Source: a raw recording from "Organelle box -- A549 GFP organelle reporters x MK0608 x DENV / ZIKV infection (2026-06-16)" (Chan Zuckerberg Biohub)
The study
Live A549 human lung adenocarcinoma cells carry a GFP organelle marker and an mCherry virus reporter. Wells combine no infection or infection with the antiviral MK-0608, which blocks viral genome replication, or its solvent DMSO. With this marker the collection has uninfected and dengue-infected wells, each with DMSO or 30 uM MK-0608, to allow comparison.

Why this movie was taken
It is one of 16 fields of the dengue plus DMSO well (C1); fields may overlap and are not independent replicates. Top left: GFP-SEC61B, marking endoplasmic reticulum (ER). Top right: label-free phase, one plane. Bottom left: mCherry pAL40, a dengue infection sensor; from general knowledge, not the record, such sensors are ER-anchored and designed to move to the nucleus when cut by the viral protease. Bottom right: merge, GFP green, mCherry magenta. Four frames at 0, 6, 12 and 18 h after the first, which came a few hours after virus was added (exact delay and dose not given). Spinning-disk confocal, 0.353 µm per pixel. GFP is a maximum projection that may not span the cells' depth. Fluorescence is shown at fixed contrast, gamma 0.7; bright parts can saturate. No bleaching, drift or focus correction was added. Cells can move, divide or detach unseen between frames.

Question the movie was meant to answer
Do the ER marker, the sensor signal and the cells' appearance change over 18 h in a dengue-infected, vehicle-treated well, and if so, how and in which cells?

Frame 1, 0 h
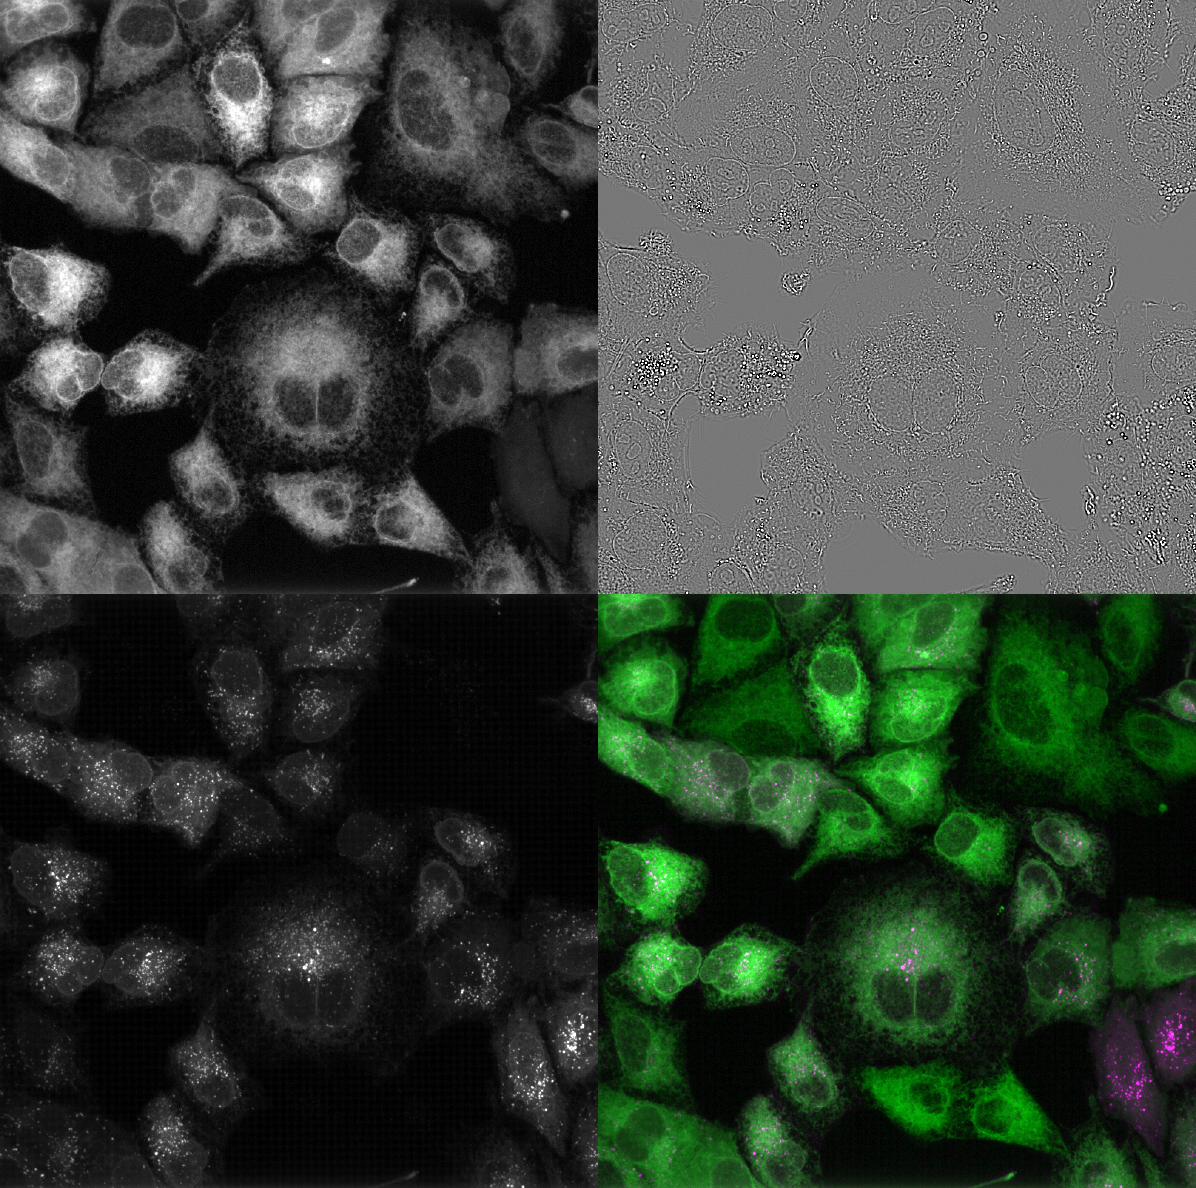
These A549 lung cells are the host system that dengue virus depends on: its genome is translated at the rough ER, and its replication complexes form in invaginations of ER membrane. GFP-SEC61B, a subunit of the protein-import channel, reports that membrane. The pAL40 sensor should stay ER-anchored until the viral NS2B-NS3 protease cuts it, releasing mCherry to the nucleus. With only DMSO present, nothing blocks genome replication, so the movie asks which cells reach that stage and what happens to their ER.

At this point the ER looks ordinary. It is continuous with sharp nuclear envelopes, dense beside the nuclei and drawn into a fine peripheral network, best seen in the large, flat binucleate cell. Marker level varies widely, and two neighbours carry strong sensor but little SEC61B, probably reflecting uneven transgene expression.

The sensor gives a faint ER and nuclear-rim signal plus bright perinuclear puncta, while nuclei are darker than the surrounding cytoplasm or about as dim. No cell therefore shows clear cleavage, which fits the few hours since virus was added but does not show who is infected; cells with little sensor could not report it anyway. Uninfected cells carry the same puncta, so these are not replication sites; they are probably mCherry surviving in lysosomes, or sensor aggregates. Most cells are spread and attached, some rich in phase-dense granules or vesicles.

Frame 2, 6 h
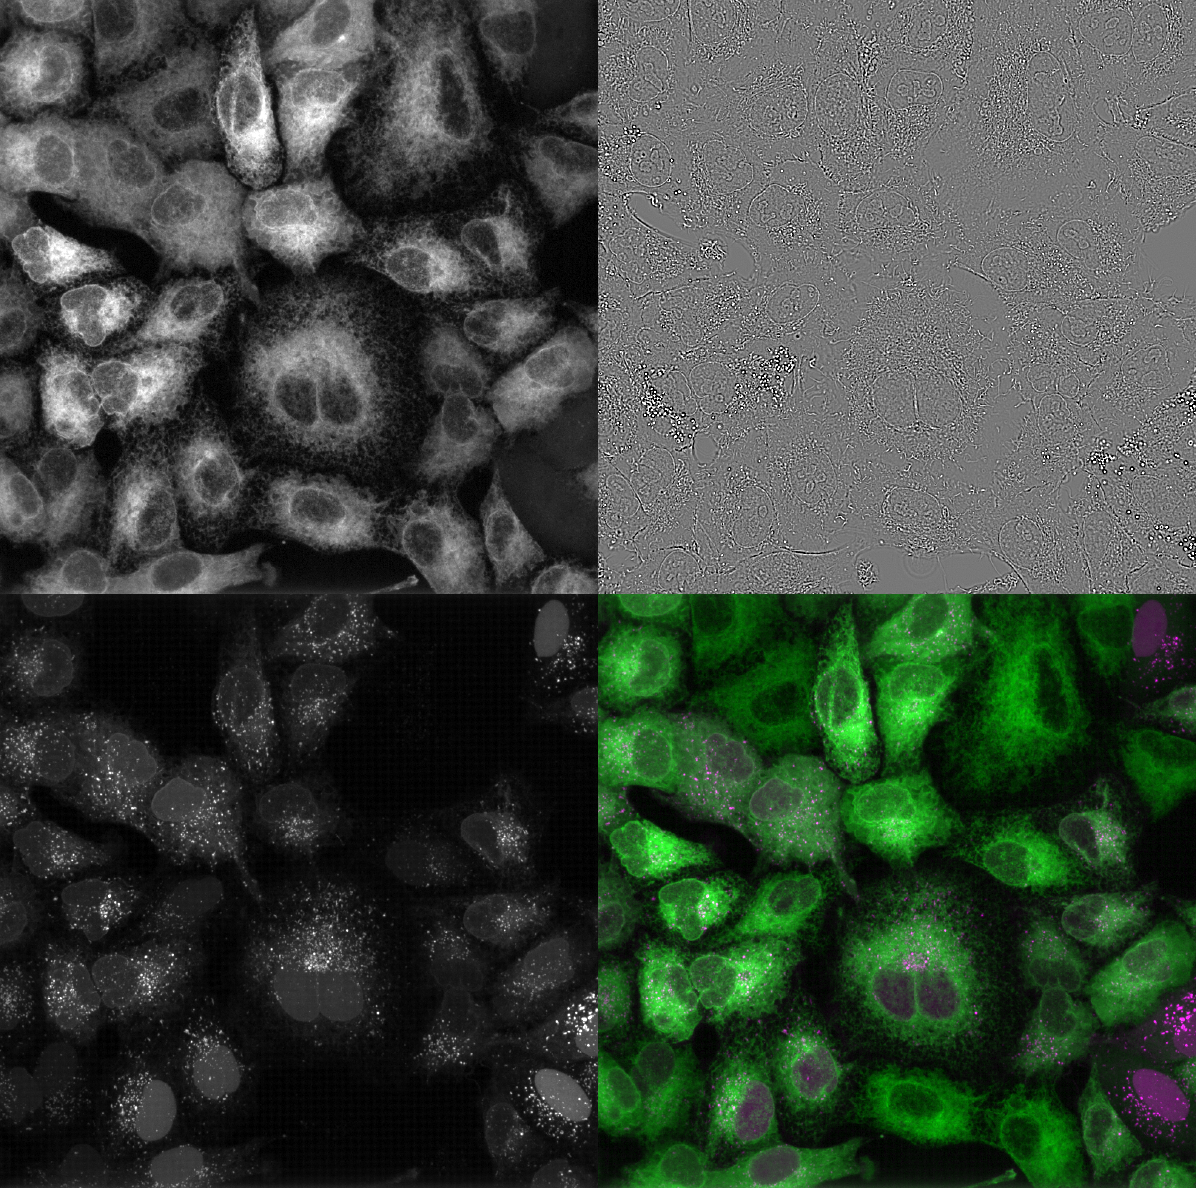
The dengue protease has probably become active in a subset of cells, because mCherry now fills nuclei that held little of it at 0 h. About nine cells show it. Both nuclei of the large binucleate cell have filled about equally, as expected if a shared cytoplasm supplies both with cleaved sensor. Two smaller cells beside it, a cell in the upper cluster, low-SEC61B cells at the field's edge and a few others have also responded. Their nuclear envelopes remain sharp, which argues for import of released mCherry rather than leakage through broken envelopes. Viral protein has therefore probably accumulated: fields from the uninfected wells show almost no such filling, which argues against nonspecific cleavage. In other work, a similar ER-anchored dengue sensor began entering U2OS nuclei about 8 h after infection (PMC9640912), a comparable delay.

The response is uneven: many neighbours keep dark or faint nuclei, from later infection, no infection or too little sensor. Nuclear brightness also depends on sensor level, so it does not rank viral load. The puncta persist in responding cells.

The ER lags behind: the binucleate cell keeps its fine network, and only one responding cell shows a small SEC61B-dense juxtanuclear patch, perhaps early remodelling. Cells have moved and cover more of the gaps, without obvious widespread death.

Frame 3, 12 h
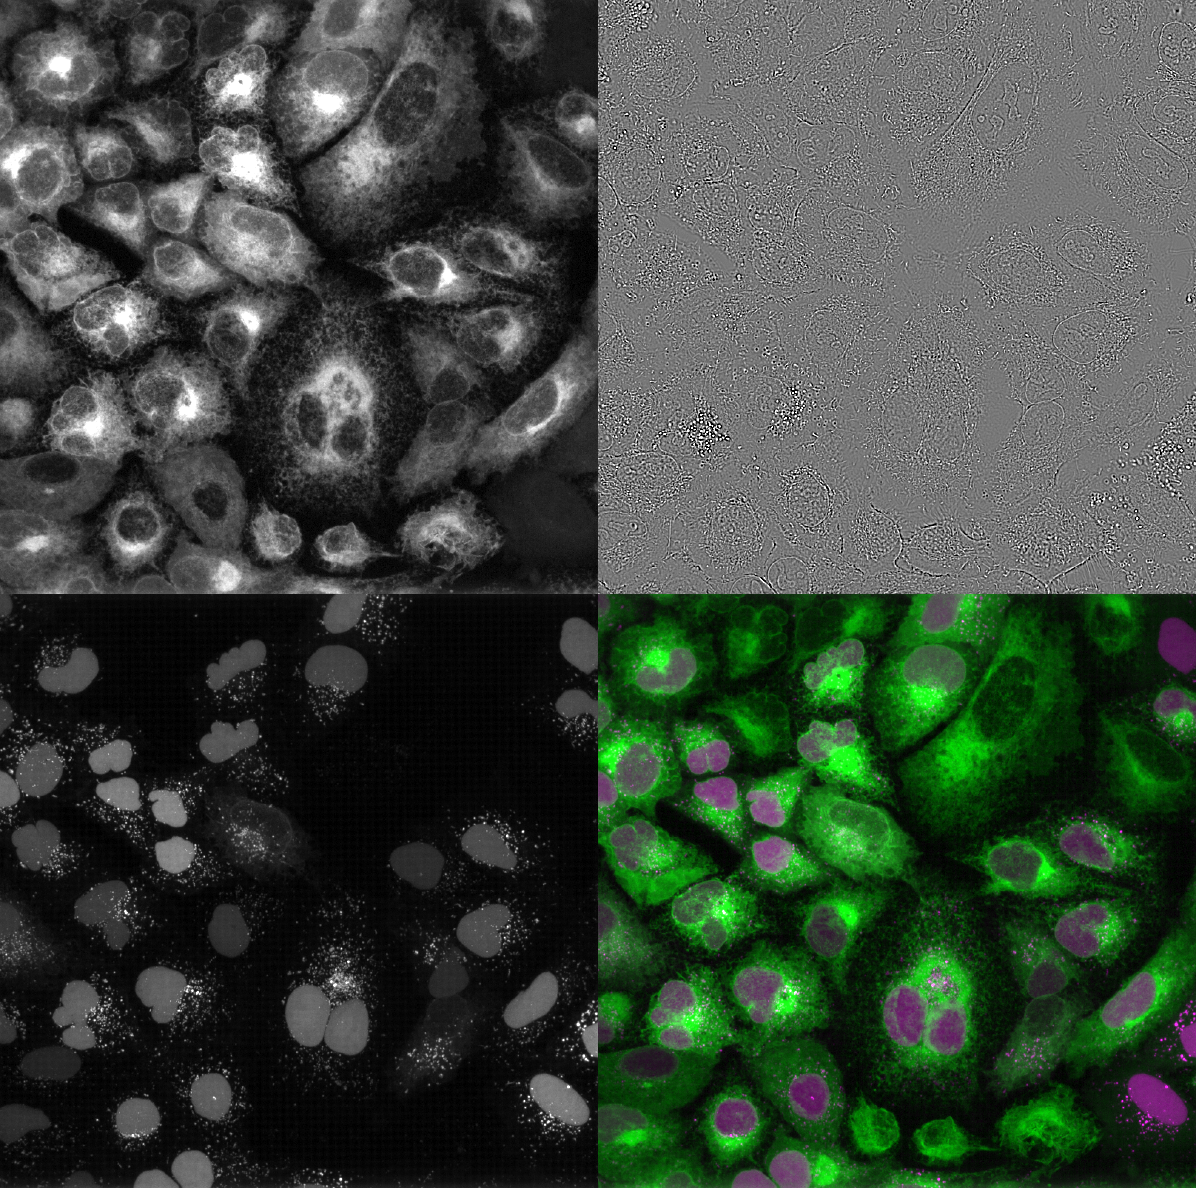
Viral protease activity has probably spread to most cells able to report it, and ER reorganisation has followed. mCherry now fills most sensor-bearing nuclei, and many of these cells have gathered SEC61B into a compact patch beside the nucleus, often in its indentation. The binucleate cell, which responded by 6 h with a normal network, now has dense ER around both nuclei, with round gaps where its mCherry puncta cluster, probably lysosomes or other organelles. This supports cleavage preceding visible remodelling.

Uninfected fields do not develop such patches. In other work, Zika and dengue draw the ER into one compact juxtanuclear mass, and Zika's bends the nucleus into a bean shape (PMC8699624). The patches may therefore contain replication membranes, but crowded or thickened ER would look similar. A sensor-positive central cell with a dark nucleus keeps diffuse ER, strengthening the link, although some low-SEC61B responders also lack patches.

Three cells with almost no sensor, two small and one broader, have condensed or tangled ER, perhaps from unreported infection or stress. In the upper cluster, four small nuclei with the field's strongest sensor lie where two larger sensor-rich cells lay at 6 h, so both probably divided unseen. Most cells remain attached.

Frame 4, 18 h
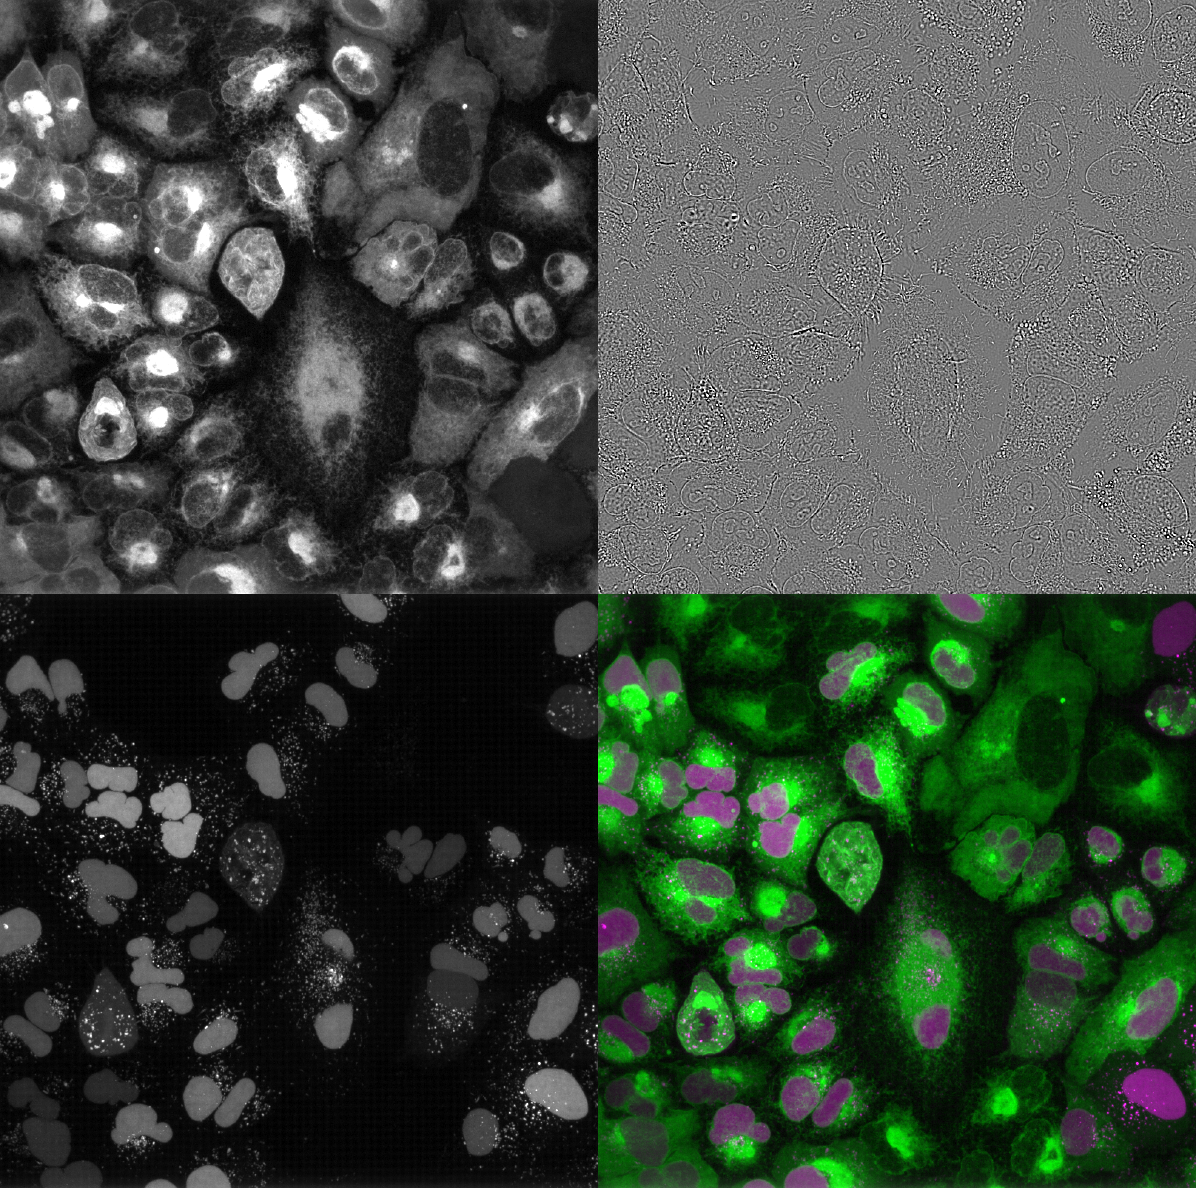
The infected cells have probably carried ER remodelling further, while protease reporting has gained little because most sensor-bearing nuclei were already filled at 12 h. Many responders now hold SEC61B in dense patches against nuclei that bend or lobe around them. The large sensor-poor cell keeps a mostly diffuse ER, but three other cells with almost no sensor have compact patches. Uninfected fields lack these, so such cells are probably infected but unable to report it.

The binucleate cell, if it is the same one, argues against a one-way build-up: its nuclei lie apart around the mCherry puncta, and its dense perinuclear ER has become a diffuse central mass. The cell has also narrowed and its nuclei look much smaller, so a change of shape or tilt may explain part of this.

Infection probably does not stop division. Two neighbours whose nuclei were already filled at 12 h are replaced by two pairs of small cells. Their nuclei fall from 228 and 269 µm² to about 95 and 125 µm² each, and the four together hold the same total mCherry as the two before, as expected if each responder split in two.

Three rounded cells have mCherry spread through the cell rather than held in a nucleus. In two of them it also fills ER-poor regions, as freed mCherry would after the nuclear envelope opens, and one keeps a dense SEC61B cap beside an ER-free centre. In the central one it partly follows the ER, so much of that sensor may be uncut. They are probably mitotic, although rounding before death is possible. Most cells remain attached, so remodelling precedes any widespread killing.

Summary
Dengue translates its genome at the ER and replicates on membrane derived from it, while its protease should cut pAL40 and release mCherry to the nucleus. At 0 h the cells had reticular ER, and their nuclei held no more sensor than the cytoplasm. By 6 h mCherry had entered nuclei in about nine cells, including both nuclei of the large binucleate cell, whose ER still looked normal. By 12 h most readable cells had responded, and many had gathered SEC61B into dense patches beside the nucleus. By 18 h patches were more common and often lay against bent or lobed nuclei, but the binucleate cell's dense ER had loosened. Viral protease activity thus probably preceded visible ER remodelling.

Responders probably went on dividing: between 12 and 18 h two with filled nuclei gave way to four small ones holding the same total mCherry. Three cells had rounded by 18 h, but most stayed attached.

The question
Yes for the ER marker and sensor; phase shows mainly crowding and rounding, without widespread death. Scored the same way in two fields of this well, filled nuclei rose from 1 and 3 at 0 h to 8 and 19 at 6 h, 29 and 49 at 12 h, and 33 and 50 at 18 h. Two uninfected fields, one with DMSO and one with MK-0608, never showed more than 2. SEC61B-dense patches rose from about 10 to 35 and 57 in the infected fields and stayed at 10 or fewer in the uninfected ones. Both changes are therefore linked to infection.

In two infected fields with MK-0608, sensor entry came about 6 h later (0 and 3 nuclei at 6 h, 13 and 20 at 12 h) yet reached 33 and 47 by 18 h, with almost no rise in patches. The drug therefore appears to delay the sensor response rather than abolish it. ER condensation probably needs replication, or more viral protein than suffices to cut the sensor. This rests on one well per condition, whose fields are not independent replicates. Not every responder has a patch, dim SEC61B could hide some, sensor-poor cells cannot be scored and six-hour gaps prevent reliable tracking of most cells.

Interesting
First, nuclei often bend around SEC61B patches. In Zika-infected cells a compact ER mass sits at the centrosome and the nucleus beside it becomes bean-shaped, and dengue forms a similar mass (PMC8699624). Here compact ER may push on the nucleus, or may fill a centrosomal indentation or a lobe left by abnormal division; uninfected A549 nuclei are sometimes lobed too. Faster imaging with centrosome and lamin labels, plus electron microscopy, would test this.

Second, the binucleate cell's ER condensed at 12 h and loosened by 18 h, while its nuclei separated around the puncta and appeared much smaller. Remodelling may be reversible, or the cell may have changed shape or tilted. Confidence is low from one cell; frequent z-stacks with dsRNA or NS3 staining afterwards would help.

Third, the three rounded cells at 18 h differ. The central one lies near the 12 h cell with a dark nucleus and diffuse ER, and its mCherry partly follows the ER, so it may be dividing with uncut sensor and need not be infected. In the other two mCherry also fills ER-poor regions, and one keeps a dense SEC61B cap, suggesting infected cells entering mitosis with their remodelled ER, or dying. Uninfected fields contain similar rounded cells, which favours mitosis. Imaging every 10 minutes with a DNA dye, then NS3 staining, would settle it.

